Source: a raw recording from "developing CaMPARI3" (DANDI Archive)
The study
CaMPARI is a fluorescent calcium sensor that violet light converts permanently from green to red while calcium is high. It also dims reversibly on binding calcium, the opposite sign to GCaMP. To develop CaMPARI3, candidate variants were expressed in mice with viral vectors and compared by two-photon imaging of the living visual cortex.

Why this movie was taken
It is one of many recordings made to compare variants. Living mouse phpV7-3 expresses CaMPARI1 variant 7 from a PHP.N-capsid virus injected retro-orbitally. Excitation 950 nm; depth 115 µm by the recording's name. It was recorded during visual stimulation, type and timing not stored. Left: fluorescence, in which active neurons should darken. Right: same area, fall below each pixel's 85th percentile in the clip, in noise units (1 black, 10 white), so dimming appears white. 150 frames, 0.4 s apart, 0 to 59.6 s; each averages 12 raw frames (30 Hz). It is a 172x172 px crop of a 512x512 field, enlarged twofold, smoothed in time and space (more on the right); scale not recorded. Crop and excerpt were chosen using the authors' traces, so not randomly. Motion and bleaching are uncorrected; flickering mottle is noise, and movement, stray light or vessel shadows can also show.

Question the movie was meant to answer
Does this variant's fluorescence change in living cortex during visual stimulation, and if so where, when and for how long?

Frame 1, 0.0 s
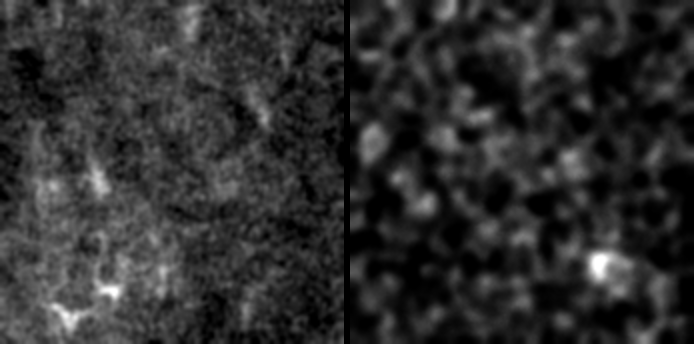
This is upper visual cortex in a living mouse, 115 µm down by the recording's name. Other work puts the border of layers 1 and 2 in this area at about 120 µm [PMC7092962], so cell bodies here probably lie among dense dendrites and axons. The capsid delivered CaMPARI1 variant 7 through the bloodstream, so expression is probably widespread but uneven. When a neuron fires, voltage-gated channels admit calcium; the sensor's calmodulin binds it and grips its partner peptide, dimming the fluorophore. Pumps and exchangers then clear the calcium and brightness should return. The experiment asks whether visual stimulation drives this reversible dimming; violet-driven conversion is a separate readout.

At the opening, the tissue glows weakly, with brighter streaks and angular, branched fragments that may be strongly labelled processes or non-neuronal cells. One compact site already sits well below its own bright level, as a thick crescent around a less affected centre. That shape would suit a cell body whose cytoplasm holds the sensor while the nucleus largely excludes it, as in published CaMPARI, which carries a nuclear export signal. A calcium rise under way is therefore plausible, but its onset was missed, and a single frame cannot exclude movement. The tissue around it also sits below its bright level nearly everywhere, so a shallow dimming of cells and neuropil is probably shared; no single patch of the weaker mottle can be told from noise.

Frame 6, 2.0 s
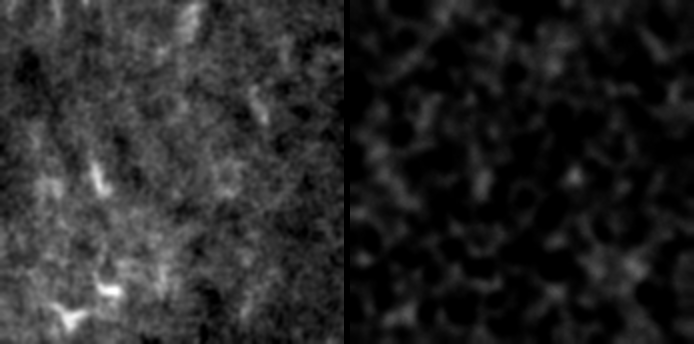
The presumed cell body with the dimmed crescent is regaining its fluorescence, as expected if pumps and exchangers are clearing calcium and the sensor is releasing it. It starts about 6% below its surroundings at 0.4 s, has recovered roughly half of that by 1.2 to 1.6 s, and by 1.2 s the deficit forms a ring around a spared centre, as cytoplasm around a nucleus would. This reversibility strengthens the reading of a calcium transient. The decline over one to two seconds reflects both calcium removal and sensor unbinding, blurred by the temporal smoothing.

A second cell, up and to the left of it, probably has a weaker transient of its own. Its deficit becomes clearest at 0.8 to 1.2 s, about 4% below its surroundings, while the first cell is already recovering, and its centre stays dim until 1.6 to 2.0 s. It therefore emerges as a ring because its centre is dimmed; a centre that can dim holds sensor, so this need not be an empty nucleus.

The deficit also eases across the whole field, so part of the recovery is shared, through calcium clearance in neuropil, a focus change or edge effects of smoothing. The tissue does not shift sideways. Without stimulus timing, neither cell's recovery can be tied to vision.

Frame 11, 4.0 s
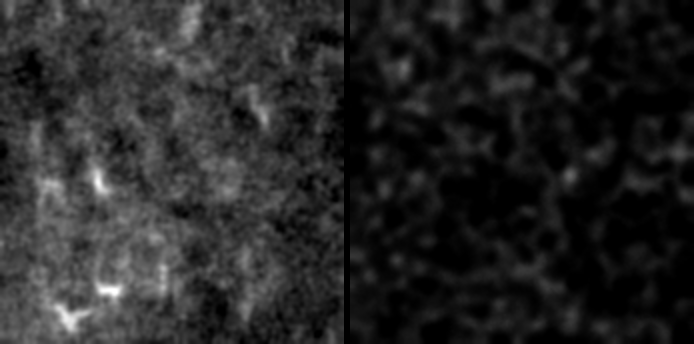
The imaged cortex is now in a quiet stretch, though not yet at its brightest. The presumed cell body with the dimmed crescent completes its recovery: a faint residual deficit at 2.0 s sinks into the surrounding mottle by about 3 s and does not return clearly through 4.0 s. A weak, incomplete outline is now discernible there, as expected if sensor in its cytoplasm has released calcium and regained fluorescence. Resting pumps and exchangers are probably holding calcium low, so staying bright is this sensor's inactive state.

The second, ring-shaped cell also recovers. Its centre roughly doubles its excess over the surrounding tissue by about 2.8 s and then holds, filling the ring, while its rim hardly changes. That fits the tail of its weaker transient. A small deficit near the centre still comes and goes between frames, at a strength noise could produce.

Other patches drift and fade without taking a cell's shape, and the tissue as a whole neither dims nor brightens. No new calcium transient can be claimed, though small or single-spike events could be hidden by noise.

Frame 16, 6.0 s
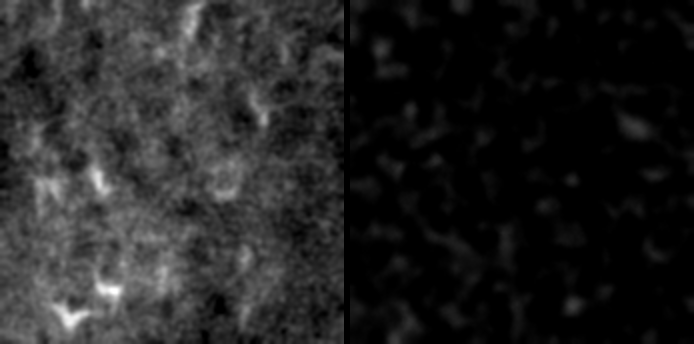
The cortex stays quiet, with no clear calcium transient, and its fluorescence moves closer to its bright, calcium-poor level. The remaining deficit thins across most of the field between about 4.4 and 5.6 s, in cells and neuropil alike, a gain of about 1%. Falling calcium in the background of dendrites and axons would do this, and so would a slow change in focus or blood volume. The tissue does not move sideways, and the frames do not otherwise separate these causes.

The second cell now shows a clearer ring, its lower rim brightening from about 5.2 s around a darker centre. A cell body with sensor in the cytoplasm and less in the middle would look like this, but the contrast between rim and centre varies by about this much through noise alone. The deficit near its centre has weakened along with the rest of the field, so there is no sign of ongoing activity.

The first cell shows no renewed dimming. Beside the branched fragment in the upper right, a faint deficit appears at 5.6 s and strengthens by 6.0 s, still too weak to call a response.

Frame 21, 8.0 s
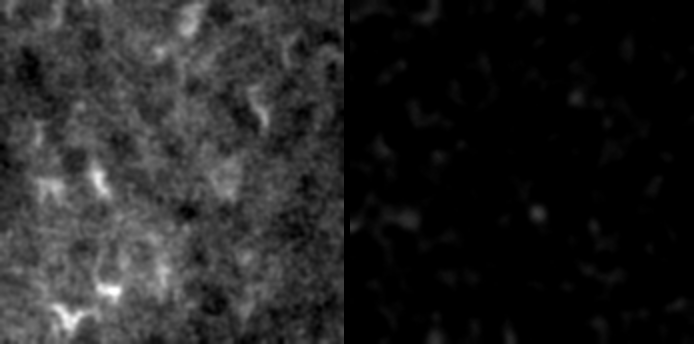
The cortex remains quiet and brightens to the highest level so far at about 7.6 s, as low calcium in cells and neuropil would produce. The second cell turns from a ring around a dark centre at 6.0 s into a more evenly filled body by 7.2 to 8.0 s. Its rim hardly changes while its centre gains. The centre dimmed in the opening seconds, so it holds sensor, and its last calcium may now be leaving. A small move of the imaging plane toward cytoplasm above or below a nucleus would look similar, and noise could account for much of the change. The branched fragments, which should also change if the plane moved, vary no more than noise allows.

The faint deficit beside the upper-right fragment weakens by 6.4 s and is lost by about 7.2 s, so it was probably not a response. A tiny deficit below and left of the second cell builds from about 6.8 s and persists at 8.0 s. It overlies a dark spot smaller than a cell body and is no stronger than chance fluctuations elsewhere, so it is not evidence of local calcium entry.

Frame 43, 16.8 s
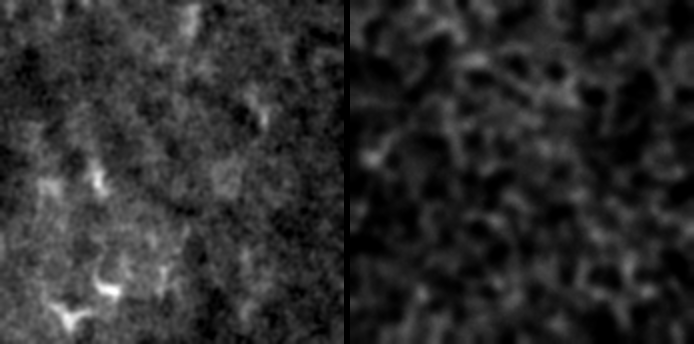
The cortex as a whole dims twice, abruptly each time: cells and neuropil lose over 2% of their fluorescence between 8.0 and 9.2 s, recover slowly and unevenly by 15.2 s, then lose slightly more between 15.6 and 16.8 s. The two falls start 7.6 s apart. A fall in about a second with slower recovery fits synchronized calcium entry into many dendrites and axons, which visual drive or a spontaneous change in brain state could produce; in other mice, gratings drive neuropil in this layer strongly and reliably [PMC5519560]. A shift in focus or blood volume could also dim the tissue together. Brighter tissue loses more light than darker tissue, which argues against a uniform change in stray light. The tissue does not move sideways, and the fragments' small shape changes do not exceed noise.

The first cell probably dims again at 10.8 to 11.6 s, to nearly 5% below its surroundings, as a narrow deficit on the flank that was strongest in the opening crescent. This second, weaker event follows the first fall by nearly three seconds, and an equally strong chance patch is possible. The second cell stays filled and fades mainly with its surroundings. The tiny deficit beside it no longer stands out.

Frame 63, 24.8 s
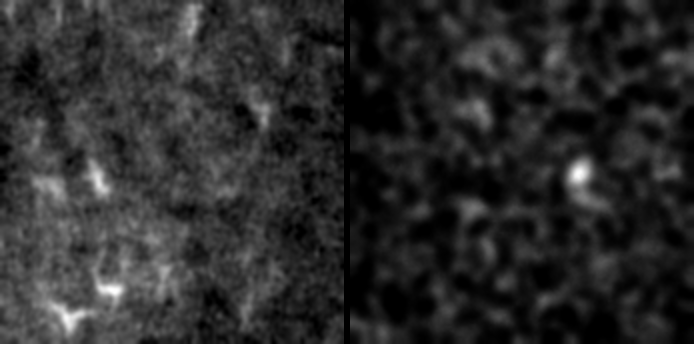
The second cell has probably just begun a calcium transient. It starts to fade at 23.6 to 24.0 s and by 24.8 s its centre has lost nearly all of its excess over the surrounding tissue, its rim about a third. Spiking that opens voltage-gated calcium channels would load the cytoplasm and dim the sensor within this roughly one-second window. The loss is strongest in the centre and upper part, the same place that was dim in the opening second, so this is probably a sensor-filled region and not an empty nucleus.

The tissue around it recovers from the shared dimming by 18.8 s, dims slightly around 19.6 to 20.8 s, and is bright at 23.6 s. It then falls by 2.7% in 1.2 s, as abruptly and as deeply as at 16.8 s and about 8 s after that fall. The cell therefore joins the shared dimming, with a loss two to three times larger than its neighbourhood's. A common input, such as a repeating stimulus, could drive both; a focus shift remains possible, but nothing moves sideways and the brightest fragments keep their shapes. At 16.8 s the cell stayed visible under similar shared dimming, so background change alone cannot explain its loss.

Fainter patches in the upper tissue dim at the same time and could be other cells, but are near the noise. Recovery will be the test, and any link to vision remains unproven.

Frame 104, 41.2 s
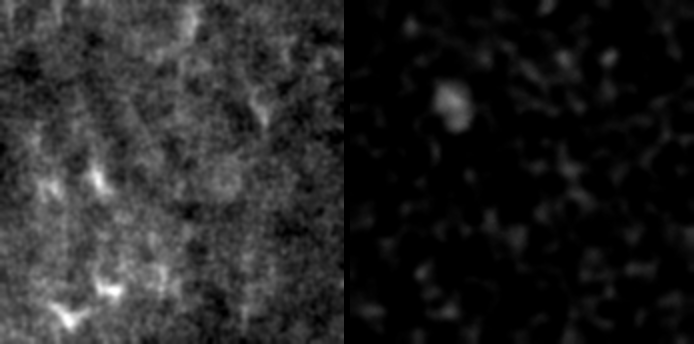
A third site, in the upper-left tissue, has probably begun a calcium transient. It matches its bright level at 39.6 s and loses fluorescence from 40.0 to 40.4 s until 41.2 s across a compact, two-lobed area about the size of the second cell. Calcium entering during spiking would dim the sensor this fast. The area is filled rather than ring-shaped, as expected if the plane cuts cytoplasm above or below a nucleus, though no clear cell outline was visible there beforehand. The tissue dims by 1.6% at the same moment, so a shared cause contributes, but it does not shift sideways and nothing else dims as convincingly.

The second cell has passed its recovery test: half of its loss is regained about two seconds after the trough, and it is back at its level by about 29 s, so the reversible transient lasted about five seconds. It forms a clear disc at 32.0 s and again at 37.2 to 40.0 s.

The whole tissue dims once more, from 31.6 to 32.8 s, without a convincing cell response. With this fall and the one at 39.6 s, the shared dimming has now returned about every 8 s since 8.0 s. The second cell and the third site begin to dim about 16 s apart, two such cycles, so a repeating trigger could lie behind both even though the cells differ in which cycle they answer. Visual drive is one candidate; it remains unproven because no stimulus times are stored.

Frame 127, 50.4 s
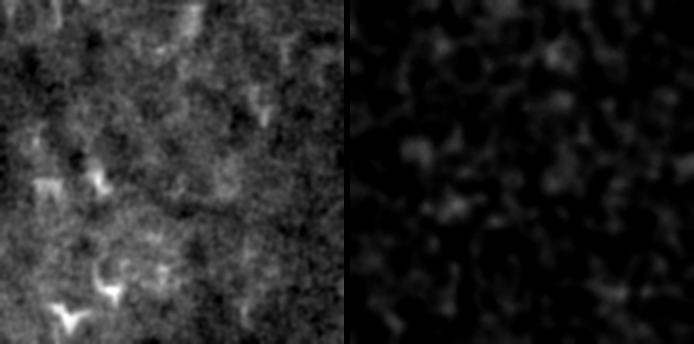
The third site has recovered, which supports its dimming as a brief calcium transient. It began to dim at 40.0 to 40.4 s, was dimmest at 41.2 s and returned to its bright level by 42.8 s, so the whole event lasted under about three seconds. As it fades at 42.0 s the deficit is faintly ring-like, its centre recovering first, which suits a cell body. Pumps and exchangers have probably cleared a small calcium load from a short burst of spikes, letting the sensor release calcium and brighten. The tissue shows no sideways movement that could mimic this.

The cortex then stays near its brightest, calcium-poor level through 47.2 s, with no cell standing out. It dims again in two steps, falling from 47.2 to 48.4 s, partly recovering by 49.2 s and falling deeper by 50.4 s, in scattered patches. The first step comes 7.6 s after the fall that began with the third site, so it keeps the roughly 8 s spacing of the earlier shared dimmings, as a repeating drive to neuropil would. A rhythm in blood volume or focus could do the same. No patch matches the third site, and the second cell only fades with its surroundings, so there is no new convincing cellular response.

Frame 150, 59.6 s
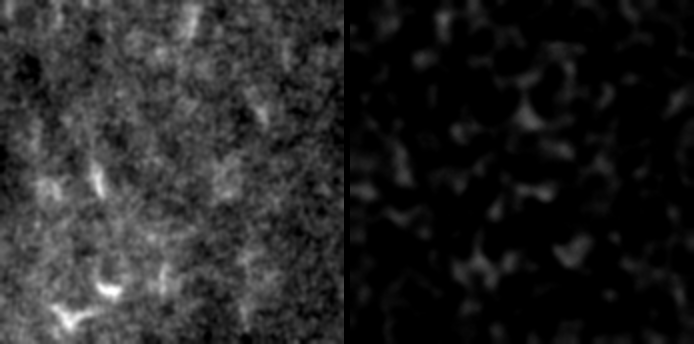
The cortex returns to quiet and ends the clip without a new convincing calcium transient. The shallow deficit shared across the tissue at 50.4 s is mostly gone by 51.6 s, and cells and neuropil stay near their bright, calcium-poor level, with small ripples, to a maximum at 56.8 s. If the roughly 8 s rhythm of shared dimming had continued, another strong fall was due at about 55.5 s; only a shallow one follows, from 57.2 to 58.8 s. The rhythm has therefore weakened or slipped, which a stimulus that drives the neuropil unequally or a spontaneous rhythm could both produce.

The second cell remains visible, ring-like at 52.0 s and more filled afterwards, differences that noise could produce, so its cytoplasm has probably stayed low in calcium. The lower fragment's thin arms come and go no more than noise allows and say little about imaging depth.

Scattered deficits strengthen from 58.4 s to the end, the most visible a small wedge in the upper tissue, but none outlines a cell body, smoothing is weaker at the clip's edge, and recovery cannot be tested. Overall, three sites offer plausible brief, reversible transients; without stimulus times, none can be called a visual response.

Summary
CaMPARI1 variant 7 reports calcium by losing brightness. Spiking admits calcium through voltage-gated channels, the sensor binds it and dims, and pumps and exchangers then restore the bright state. In this upper visual cortex, three compact sites probably went through that cycle. The first, a crescent and then a ring fitting cytoplasm around a nucleus, was already dim at 0.0 s, was half recovered by 1.2 to 1.6 s and fully by about 3 s; it probably dimmed again, more weakly, around 11.2 s. The second, a visible cell body, probably dimmed weakly near 1 s and clearly from 24.0 s, was dimmest at 24.8 s and was back by about 29 s. The third began to dim at 40.0 to 40.4 s, was dimmest at 41.2 s and recovered by 42.8 s. The tissue as a whole also dimmed by about 1.6 to 2.7%, within 1.2 to 1.6 s each time, starting at 8.0, 15.6, 23.6, 31.6, 39.6 and 47.2 s, close to every 8 s; it recovered more slowly after most of these falls. The clear dimmings of the second and third sites began with two of these falls. No sideways movement was found, and apparent changes in fragment shape did not exceed noise.

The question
The movie answers this partly. Fluorescence does change: three sites of roughly cell-body size darken locally and recover, as this sensor should when calcium rises and falls. The best evidence is 0.0 to 3 s for the first (onset missed), 24.0 to about 29 s for the second, and 40.0 to 42.8 s for the third. Complete events lasted under three to about five seconds, including smoothing. Sideways movement is excluded as a cause, but a small change in depth is not. Vision is a plausible driver but is not proven. The roughly 8 s spacing matches a published CaMPARI protocol in mouse visual cortex, with gratings in 8 directions for 4 s, 4 or 8 s of gray and 5 repeats, recorded at 950 nm and 30 frames per second [PMC9871923]; forty such 8 s trials last 320 s, and this recording's 9,640 frames last 321 s. Against this, stimulus times are not stored, the rhythm weakens after 50 s, and five other clips from the dataset, one from the same mouse, show no such 8 s recurrence. The excerpt was also selected for activity, so it cannot show how often cells respond.

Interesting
1. Cells and neuropil dimmed together about every 8 s, most strongly at 9.2, 16.8 and 24.8 s. The fast fall and usually slower recovery suit calcium entering many dendrites and axons, and gratings do drive neuropil in this layer strongly, more so under light anesthesia [PMC5519560]. Slow oscillation of blood vessels or a focus change could also contribute; uniform stray light fits poorly, because brighter tissue lost more in those three falls. I am confident of the recurrence in this excerpt, much less of its cause. Aligning the recording to the stimulus log would test it directly, and a calcium-insensitive fluorophore alongside would expose optical causes.

2. The brightest branched fragments showed no strong dimming like the three sites. They may be glia, autofluorescent material or processes of inactive neurons. I am fairly sure of the observation, but not of their identity. Depth stacks, imaging of uninfected tissue and cell-type staining would identify them.

3. The three sites dimmed in different patterns: the first as a crescent and ring, the second mainly in its centre, the third as a filled area that recovered soonest. The second cell's centre therefore holds sensor, so its occasional ring shape need not mark a nucleus. The durations may reflect different spike numbers. Confidence is low, with few events per site and noisy signals. Faster volumetric imaging with cell-attached recording would test this, and a nuclear marker would settle the geometry.

